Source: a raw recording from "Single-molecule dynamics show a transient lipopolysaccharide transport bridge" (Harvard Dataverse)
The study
The authors label one subunit of the LPS transport machine (LptA, B, C, D or E) in bacteria (live Escherichia coli, inferred) and film single molecules by TIRF, which lights only the side of each cell next to the coverslip. These proteins carry LPS from inner to outer membrane.

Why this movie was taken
It is one of many tracking recordings comparing cells with and without an arabinose-inducible LptC-LptA fusion protein. This is an uninduced control, without arabinose. Yellow to white: labelled LptB, the cytoplasmic ATPase of the inner-membrane complex (subunit inferred from strain number; tag and dye unknown). Blue: cell bodies from one inverted phase-contrast still taken about 18 s earlier and repeated in every frame, so it cannot show change and may be offset. 150 frames, 0.10 s apart, 0 to 15.2 s of a 41 s recording; no stimulus recorded. Spot-rich 30.7 µm crop, 0.080 µm per pixel, lightly smoothed, static background subtracted, fixed contrast; no bleach or drift correction. Spots may bleach, blink or leave the lit zone; some may be dye on glass. Brightness and spot counts cannot be compared between movies.

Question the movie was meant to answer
How do individual LptB spots behave in uninduced cells, as a baseline for induced ones?

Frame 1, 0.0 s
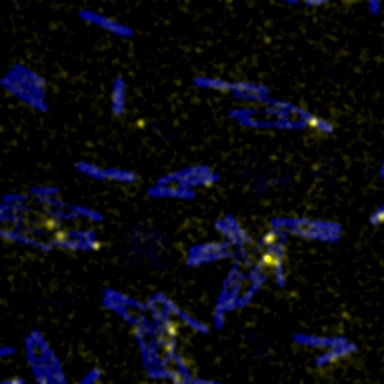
Escherichia coli builds lipopolysaccharide (LPS) inside the cell and must move it to the outer membrane. In established models, a dimer of the ATPase LptB sits on the cytoplasmic face of the inner membrane, bound to LptF, LptG and LptC. ATP hydrolysis by LptB drives LptF and LptG to extract LPS from the membrane and push it along a periplasmic bridge of LptC, LptA and the N-terminal part of LptD, to the LptD-LptE translocon. A complex without a bridge should drift within the inner membrane, whereas one joined to the outer membrane should be held nearly still. LptB motion may therefore report on bridging, although crowding or other contacts could also slow it. These cells were not induced to make the LptC-LptA fusion, so they provide the baseline.

At the start, distinct LptB spots mark only a few cells, including one near the tip of a cluster and a bright pair among crowded cells, while many cells show none. That fits sparse labelled LptB near the coverslip, not absence elsewhere. A spot far from any cell is probably dye on glass, and the brightest may hold several labels. One frame cannot distinguish mobile from anchored LptB.

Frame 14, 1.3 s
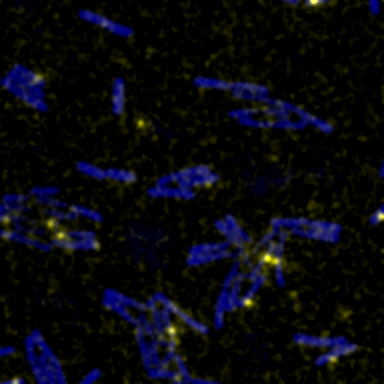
LptB in these uninduced cells already shows two behaviours: some molecules hold their place while others travel or vanish within a second. In the crowded group, the brightest spot and its close neighbour keep their positions throughout, as do two spots in the left-hand cluster. The other member of the bright pair noted earlier moves roughly 0.6 µm in 0.2 s and is gone by 0.4 s. The spot near the cluster tip works about 0.7 µm toward the pole by 0.6 s, brightening, dimming and brightening again on the way, and is lost by 0.9 s. At the edge of the upper-left cell block, LptB visible from 0.5 s creeps about 0.6 µm along the cells by 1.3 s. Such paths fit LptB drifting with the inner membrane, though each loss could be bleaching, blinking or leaving the lit zone.

Because native LptC and LptA are presumably present, the held spots could be bridged complexes, but label stuck to glass would look the same. The off-cell spot flickers without moving, arguing against stage drift. At 0.7 s LptB appears at a lower cell's end and stays there through 1.3 s, having perhaps diffused into view or recovered from a dark state.

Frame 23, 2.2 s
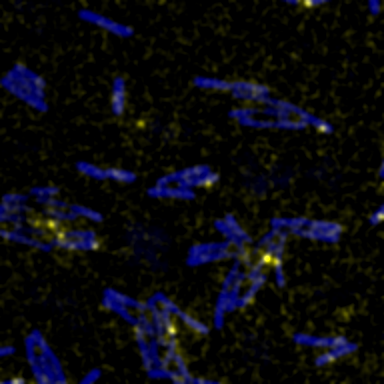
LptB at the lower cell's end switches from held to moving. It stays within about 0.1 µm from 0.7 to 2.0 s, loses about half its signal at 2.1 s, and by 2.2 s lies roughly 0.3 µm along the cell from where it was held. Dimming together with a step suggests that the complex has come loose and is drifting in the inner membrane, its light spread by motion, more than that its dye bleached. A hold of about 1.3 s followed by movement also shows that label stuck to glass is an unlikely explanation for this spot.

Most of the LptB that held its place earlier stays confined. The bright spot and its neighbour in the crowded group, the two spots in the left-hand cluster and one in the lower cluster keep their positions through 2.2 s, although some vary in brightness. A bridge to the outer membrane would produce such holding, but so would other contacts or dye on glass.

Other LptB is visible only briefly. The creeping spot at the edge of the upper-left cell block is brightest at 1.4 s and gone by 1.6 s; LptB is seen close by again from 1.9 s. Near the long cluster's tip, where a spot was lost earlier, LptB appears at 1.8 to 1.9 s, dims, and is visible again about 0.3 µm closer to the pole at 2.2 s; it may be the same molecule or a new arrival.

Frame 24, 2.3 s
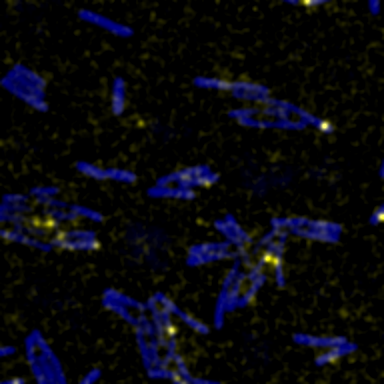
LptB near the long cluster's tip is now much brighter but has moved only about 0.25 µm, so this is a gain of signal more than a clear diffusive step. The molecule may have moved closer to the coverslip around the curved pole, recovered from a dark state, been joined by a second labelled LptB, or slowed enough to blur less within the exposure. One 0.1 s interval cannot separate these, nor show that it has become bridged.

In the crowded group, the LptB that left the lower cell's end is still dim and now about 0.4 µm from its held site, continuing along the cell. The two held LptB spots keep their places, about 0.7 µm apart, while the weaker one brightens. In the left-hand cluster one spot dims as another strengthens beside the brightest. Because the off-cell spot also changes brightness without moving, I read these in-place changes as flicker, not exchange between complexes. The held LptB remains confined, for reasons still unresolved.

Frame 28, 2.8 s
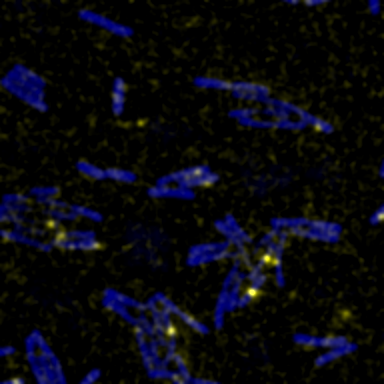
LptB in the crowded group's lower cell travels and is then held again. The dim spot that left the cell's end can be followed frame by frame: it reaches about 0.8 µm along the cell by 2.4 s, then moves little and brightens strongly by 2.8 s, about 0.9 µm from where it was first held and 3 µm from the held pair. This is what an LptB complex would do if it came loose, drifted in the inner membrane with its light smeared, and slowed at a new place. The new anchor could be a bridge to LptD-LptE or some other contact; the motion cannot tell which.

LptB near the long cluster's tip stays bright until 2.6 s while easing back from the pole, then loses most of its signal by 2.7 s. The remaining faint spot lies about half a micrometre from its 2.3 s position, so this bright spell was not lasting anchoring. Bleaching of one label while another remains is also possible.

The held pair and the main left-hand LptB spots keep their positions; one weaker spot there drifts slightly and fades out. Held and moving LptB thus coexist without the fusion, and one molecule can show both, but holding still does not prove bridging.

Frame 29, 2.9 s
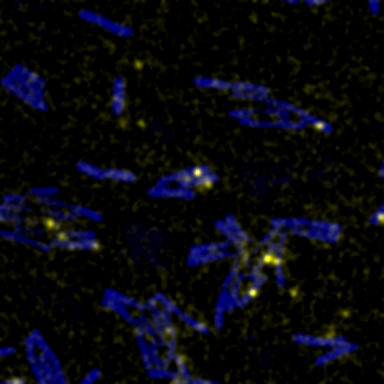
LptB in the small central cluster is now seen clearly: a faint signal near one cell's end at 2.8 s becomes bright by 2.9 s, shifting by no more than about 0.1 to 0.2 µm. LptB was probably already there and moved closer to the coverslip, slowed or left a dim dye state; a second label arriving is also possible.

LptB near the long cluster's tip brightens again while hardly moving from its 2.8 s position. This weakens permanent bleaching as the cause of its earlier dimming, unless another labelled molecule has arrived.

In the lower cluster, the bright LptB loses most of its signal in one frame, with no continuous path to a neighbouring site, so bleaching, blinking or departure from the lit zone all remain possible. The crowded group's held pair stays put, as does the lower-cell LptB at the site it moved to. Off-cell spots also brighten and dim in place, so brightness alone cannot report bridge assembly.

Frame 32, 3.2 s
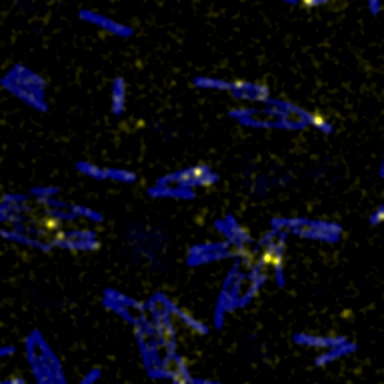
LptB near the long cluster's tip makes a short move and then holds: it shifts about 0.4 µm between 2.9 and 3.0 s, brightens, and stays within about 0.15 µm through 3.2 s. If this is one molecule, a complex drifting in the inner membrane has probably slowed, concentrating its signal, although an approach to the coverslip or a second label could also brighten it. Three frames cannot distinguish a new bridge from a brief pause.

The lower-cell LptB in the crowded group keeps its position through 3.1 s, then loses nearly all its signal in one frame, with no bright spot emerging nearby. Bleaching or blinking of one label fits best, but a fast departure remains possible. An off-cell spot nearby also fades by 3.2 s.

Another LptB appears in the upper part of the long cluster from 3.0 s and is still held at 3.2 s. The crowded group's pair remains confined.

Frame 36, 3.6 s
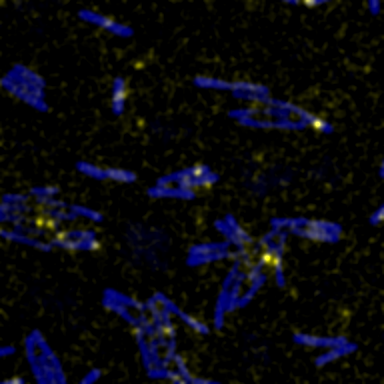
LptB near the long cluster's tip is now confined for longer than before: after a step of about 0.2 µm toward the pole by 3.3 s, it stays within roughly 0.1 µm through 3.6 s. If this is one molecule, it has kept to a patch about 0.3 µm across since 3.0 s, which favours a slowed complex over a chance pause. A bridge to the outer membrane could do this, but so could crowding or the narrow pole.

Farther back in that cluster, the LptB seen from 3.0 s weakens at 3.3 s and is lost by 3.5 s. Another, about 2 µm away, brightens only at 3.3 s; it was already faintly visible, so the first need not have travelled there.

In the left-hand cluster, LptB emerges from 3.4 s about 0.8 µm from the held spot, which dims but stays put, so this is probably a separate molecule. At 3.6 s a diffuse glow in the crowded group's upper cells may be fast LptB blurred within one exposure. The held pair remains.

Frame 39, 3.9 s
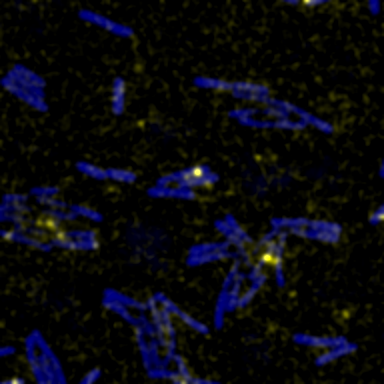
LptB near the long cluster's tip disappears in one step: it is bright at 3.6 s, gone by 3.7 s, and does not return by 3.9 s. A confined complex whose single label bleached or entered a dark state would look like this, so the loss does not show that the complex was released. Because LptB here had earlier moved about 0.4 µm in one frame, a quick slide around the narrow cell and out of the lit zone remains possible. Its confinement can be followed only from 3.0 to 3.6 s, too briefly to establish bridging.

In the small central cluster, LptB brightens strongly from 3.7 to 3.9 s while moving less than about 0.1 µm. It was already present, so it probably recovered signal, slowed or came closer to the coverslip; a second label could also have joined.

In the left-hand cluster, one held LptB fades in place, as does the newer one 0.8 µm from its neighbour. The crowded group's brightest LptB stays fixed while its partner dims by 3.9 s.

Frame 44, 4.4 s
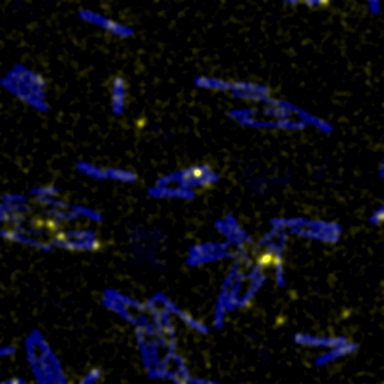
Most bright LptB remains confined over this half second, and what changes is mainly signal. In the crowded group, the brightest LptB dims at 4.0 s and recovers strongly by 4.3 s, while its neighbour brightens then weakens. Their spacing stays near 0.7 µm, so dye flicker explains this better than exchange between sites. In the left-hand cluster, LptB strengthens again about 0.8 µm from a held spot, apparently where one had faded by 3.9 s. Such a return suggests blinking at a fixed complex, although a new arrival is possible.

LptB also becomes visible in the isolated upper cell and at the edge of the upper-left cell block from 4.0 s, staying within roughly 0.3 µm in each. These molecules are probably slow, but 0.4 s cannot establish a bridge. In the short upright cell, signal lies near mid-cell at 4.1 s and near one end at 4.4 s, without a traceable path between; two molecules are as likely as one mobile complex. Off-cell spots flicker too.

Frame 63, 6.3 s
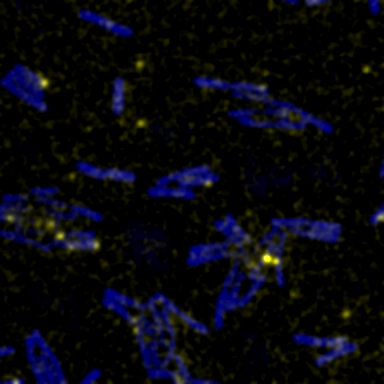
LptB in the small central cluster gives the clearest case yet of long confinement followed by sudden loss. It stays within about 0.1 µm from 4.4 to 5.9 s, as it has since 2.9 s, and is gone by 6.0 s without returning by 6.3 s, while weaker LptB about 0.9 µm away remains. It also dims almost to nothing at 5.6 s and is back at full brightness in the same place at 5.7 s, as a blinking dye on a fixed complex would. Full brightness one frame before the loss, with no drift, therefore fits bleaching or a dark state better than release, though a fast exit remains possible. Holding in place for about 3 s makes free diffusion unlikely, but does not identify the anchor.

In the long cluster, LptB appears at 5.6 s and moves about 0.7 to 0.8 µm away from the pole by 6.0 s, brightest where it pauses at 5.8 to 5.9 s; it is lost by 6.1 s. If this is one molecule, it is probably an unbridged complex drifting in the inner membrane.

At the edge of the upper-left cell block, LptB brightens near its earlier site. The crowded group's pair stays fixed, whereas two left-hand cluster spots dim in place.

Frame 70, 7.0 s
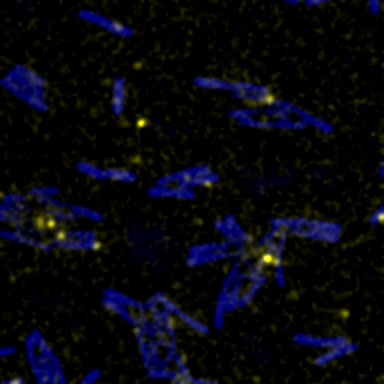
LptB at the edge of the upper-left cell block now looks mobile: it dims sharply by 6.4 s, and the remaining faint signal lies about half a micrometre from its starting place by 6.7 s, partly returns by 6.9 s and is lost at 7.0 s. If this is one molecule, it probably began diffusing in the inner membrane, its light smeared by motion or weakened as it left the coverslip. Its earlier slow spell there then need not have meant a bridge.

In the left-hand cluster, the two LptB spots about 0.8 µm apart both strengthen without moving, supporting blinking at fixed sites over repeated new arrivals. Another, farther along that cluster, fades in place by 6.7 s.

Where two cells meet in the long cluster, LptB goes from barely visible at 6.9 s to bright at 7.0 s, too recently to judge its mobility. The crowded group's brightest LptB remains fixed while its partner dims. An off-cell spot also brightens without moving, so in-place gains do not report bridging.

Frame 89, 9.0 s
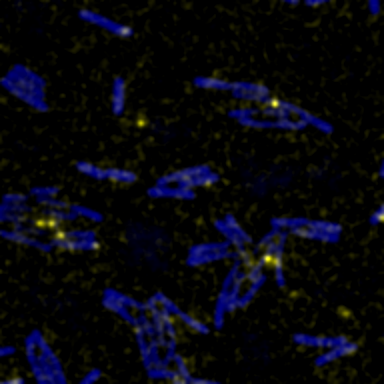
LptB where two cells meet in the long cluster changes from moving to held. Followed in every frame, it shifts about 0.3 to 0.4 µm one way by 7.4 s, returns and moves about 0.7 µm the other way by 7.8 s, then stays within about 0.1 µm from 8.0 through 9.0 s. It dims while moving and is compact once held, as expected for a complex drifting in the inner membrane that has probably been captured, with a bridge to LptD-LptE as one candidate. Crowding or a confining site at the cell end would look similar.

In the isolated upper cell, a weaker LptB signal works about 0.8 µm along the cell to its end by 8.3 s and is there again at 9.0 s, also an inner-membrane drift if it is one molecule. In the crowded group, another LptB appears by 8.4 s, about 1.6 µm from the held pair. It brightens after a shift of about 0.4 µm by 8.7 s, and is gone by 9.0 s, as expected for a mobile complex passing through view, or one that bleached. The pair itself stays fixed, as do the left-hand spots.

An off-cell spot also flashes at 8.4 s, so some brief signals are probably loose dye or label touching the glass.

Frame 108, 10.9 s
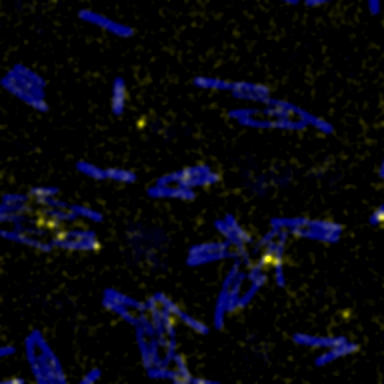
LptB where two cells meet in the long cluster stays held until 10.7 s and is gone by 10.8 s. Counting from 8.0 s, it kept within about 0.1 µm for roughly 2.7 s after its earlier movement, no looser than label fixed on the glass, so stable capture is now more likely than a chance pause. A bridge to LptD-LptE remains one candidate. Its signal was at its usual strength one frame before the loss and no bright spot emerged nearby by 10.9 s, so bleaching or a dark state fits better than release, although a fast exit within 0.1 s could be missed. Brief signals at 10.0 s, about 2.4 µm away, and at 10.2 s, about 1.3 µm away, belong to other molecules, because the held one was still visible.

At the end of the isolated upper cell, LptB fades nearly in place and is lost by 10.3 s. The crowded group's pair and the main left-hand spots stay fixed while flickering. One off-cell spot also persists in place throughout, so long confinement alone cannot prove bridging.

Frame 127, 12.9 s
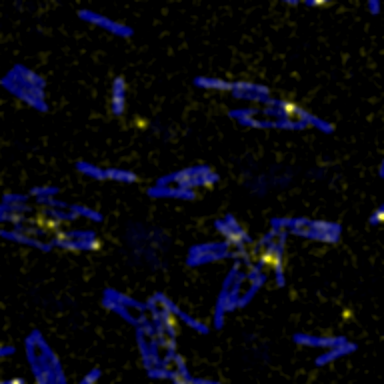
LptB in the long cluster comes and goes at one stretch of membrane before settling into view. It is weak from 11.6 to 11.8 s, bright at 11.9 and 12.0 s, missing at 12.1 s, faint again at 12.2 s, then brightens to a compact spot at 12.5 s and stays within about 0.2 µm through 12.9 s. All of this falls within about 0.5 µm, so blinking or movement toward and away from the coverslip by one complex fits better than repeated arrivals. Half a second cannot establish capture. Because another molecule flashed in this same stretch at 10.2 s while the previously held one was still in view, this need not be the molecule lost earlier in the cluster.

In the lower cluster, LptB fades after 11.2 s and is clear again at the same place by 12.9 s, favouring blinking at a fixed site. In the small central cluster, the weaker LptB at one edge is still where it has been since the start.

In contrast, a diffuse glow shifts among the crowded group's upper cells, probably mobile LptB blurred within each exposure. The bright pair and the main left-hand spots remain confined, as do the off-cell spots, so the anchor is still unidentified.

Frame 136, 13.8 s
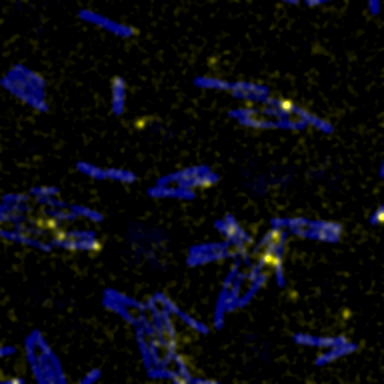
LptB in the long cluster proves less firmly held than it looked: it shifts about 0.3 µm between 12.9 and 13.2 s, dims at 13.5 and 13.6 s, then is bright again at 13.7 s roughly half a micrometre away. It stays visible in every frame, so it is probably one molecule, wandering within a patch under a micrometre across. That argues against the stable capture considered at 12.5 to 12.9 s. The dimming coincides with the move, which fits motion blur or a turn away from the coverslip, though replacement by a second molecule is possible.

In the crowded group, LptB emerges about 2 µm from the held pair at 13.2 s, stays within about 0.1 to 0.2 µm through 13.7 s, then shifts slightly toward the pair as it dims and spreads. A complex pausing and resuming diffusion would look like this. In a neighbouring short cell, LptB condenses from a glow at 13.0 s, blurs again and disappears by 13.3 s, probably another mobile complex.

The held pair and the main left-hand LptB spots stay fixed.

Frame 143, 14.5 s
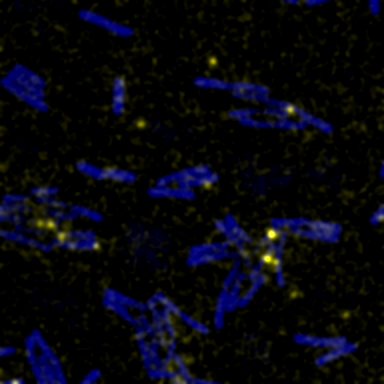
LptB in the long cluster pauses, then creeps along the cell. It holds within about 0.1 µm from 13.8 to 14.0 s, then moves through short, mostly same-direction steps to lie nearly half a micrometre away by 14.5 s. If this is one molecule, the complex is slowed but not fixed, supporting local wandering in the inner membrane over a lasting anchor. Its signal dips at 14.3 s and returns nearby at 14.4 s, so that dimming was not permanent bleaching.

In the crowded group, the LptB about 2 µm from the held pair loops through a small area. It moves about 0.5 µm toward the pair by 14.0 s, fades almost completely at 14.1 s, reappears faintly and returns toward its starting place by 14.3 s, then brightens and shifts another 0.3 to 0.4 µm by 14.5 s. It is dim while moving and bright when slow, so this is probably one complex diffusing within a patch, although blinking or a new arrival could contribute around the dimmest frame.

Signals lasting one frame in neighbouring cells are probably fast LptB. The held pair and main left-hand spots stay fixed, while an off-cell spot brightens in place.

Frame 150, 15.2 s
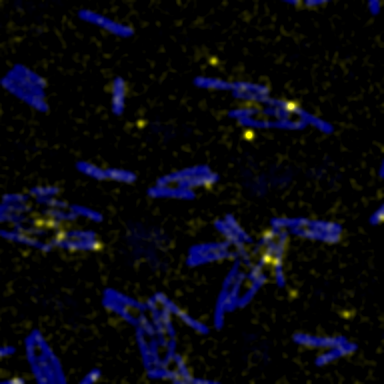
LptB in the long cluster has stopped its one-way creep: after shifting about 0.2 to 0.3 µm by 14.7 s, it stays within about 0.3 µm through 15.2 s, dimming at 15.0 s and recovering. The earlier run of same-direction steps was therefore more likely local wandering than directed travel. A complex loosely confined in the inner membrane fits better than one rigidly bridged or freely diffusing.

In the crowded group, the LptB about 2 µm from the held pair moves a further 0.25 µm or so by 14.7 s, then slows and stays within about 0.2 µm through 15.2 s, dimming sharply at 15.1 s and partly recovering. It now lies about 0.6 µm from where it paused before 13.7 s, so this looks like a complex moving between temporary stops, with dye flicker on top. The pair and main left-hand LptB stay fixed.

A new spot arrives just outside the long cluster at 15.1 s and brightens in place. It is probably dye or label sticking to glass, though the offset cell image leaves room for doubt. Without the fusion, LptB thus spans held, locally wandering and brief behaviours; the cause of holding remains unresolved.

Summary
In established models, LptB hydrolyses ATP on the cytoplasmic face of the inner membrane, powering LptF and LptG to push LPS along a periplasmic bridge to LptD-LptE. LptB should drift when unbridged and be nearly still when bridged. Neither LPS nor the bridge is seen here, only LptB motion.

Some LptB signals, including the crowded group's close pair and several in the left-hand cluster, flickered but kept their positions from 0 to 15.2 s, scattering by only about 0.03 to 0.04 µm. Others were brief: one shifted about 0.6 µm in 0.2 s and was gone by 0.4 s. Some LptB did both. At a lower cell's end, LptB was held from 0.7 to 2.0 s, travelled about 0.9 µm along the cell, and was held again from 2.8 to 3.1 s before vanishing. In the long cluster, LptB moved between 7.0 and 7.9 s, then held from 8.0 to 10.7 s. In the small central cluster, LptB stayed within about 0.1 µm from 2.9 to 5.9 s, then vanished in one frame, more likely through dye loss than release. Later LptB in the long cluster wandered locally, from 12.5 to 15.2 s. I saw no coordinated change across cells, and no stimulus was recorded.

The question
The movie answers partly. Without induction, LptB spots range from held for seconds, through wandering within a patch under a micrometre, to brief and apparently mobile. The 0.0, 2.8, 4.4, 10.9 and 15.2 s frames show persistent sites; the 2.9 to 6.0 s frames show confinement then loss; the 0.7 to 3.1 s, 7.0 to 10.7 s and 12.5 to 15.2 s frames show changing mobility. Held spots are easiest to see, because fast LptB blurs and leaves view, so the fractions cannot be judged by eye. Off-cell spots hold just as still, so stillness does not prove bridging. Sites lasting nearly 15 s also occur in one other uninduced and one induced recording, where all of them lie on cells. That argues against glass-stuck dye as the only source, and shows that such sites alone do not distinguish the conditions. Any effect of the fusion needs pooled tracks from both.

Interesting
1. LptB switched between held and moving: held, moving and held again in a lower cell (0.7 to 3.1 s), and moving then held in the long cluster (7.0 to 10.7 s). This could be bridge loss and capture. The motion is fairly clear, because each spot can be followed frame by frame; the cause is a guess. Two-colour LptB and LptD, with and without LptD depletion, would test it.

2. LptB also wandered slowly within a small patch (12.5 to 15.2 s). This may be an intermediate state, such as a partial bridge or a flexible tether, but confinement needs no bridge of this kind: the unrelated inner-membrane protein TonB was confined to a radius of about 0.27 µm in E. coli [PMC5147803]. Test whether such tracks change with ATPase-dead LptB, LptA depletion or an inhibitor of LPS synthesis.

3. Signals returned at or near earlier sites: in the left-hand cluster around 4.2 s, in the small central cluster at 5.7 s, and in the crowded group, where LptB lost by 0.4 s has a counterpart at almost the same place at 13.2 s. Blinking at a fixed complex is likeliest in the first two. The third then moved on by about 0.6 µm, so it is not stuck to glass; a favoured stopping site in the membrane is speculative. Fixed cells and a more photostable label would separate these.

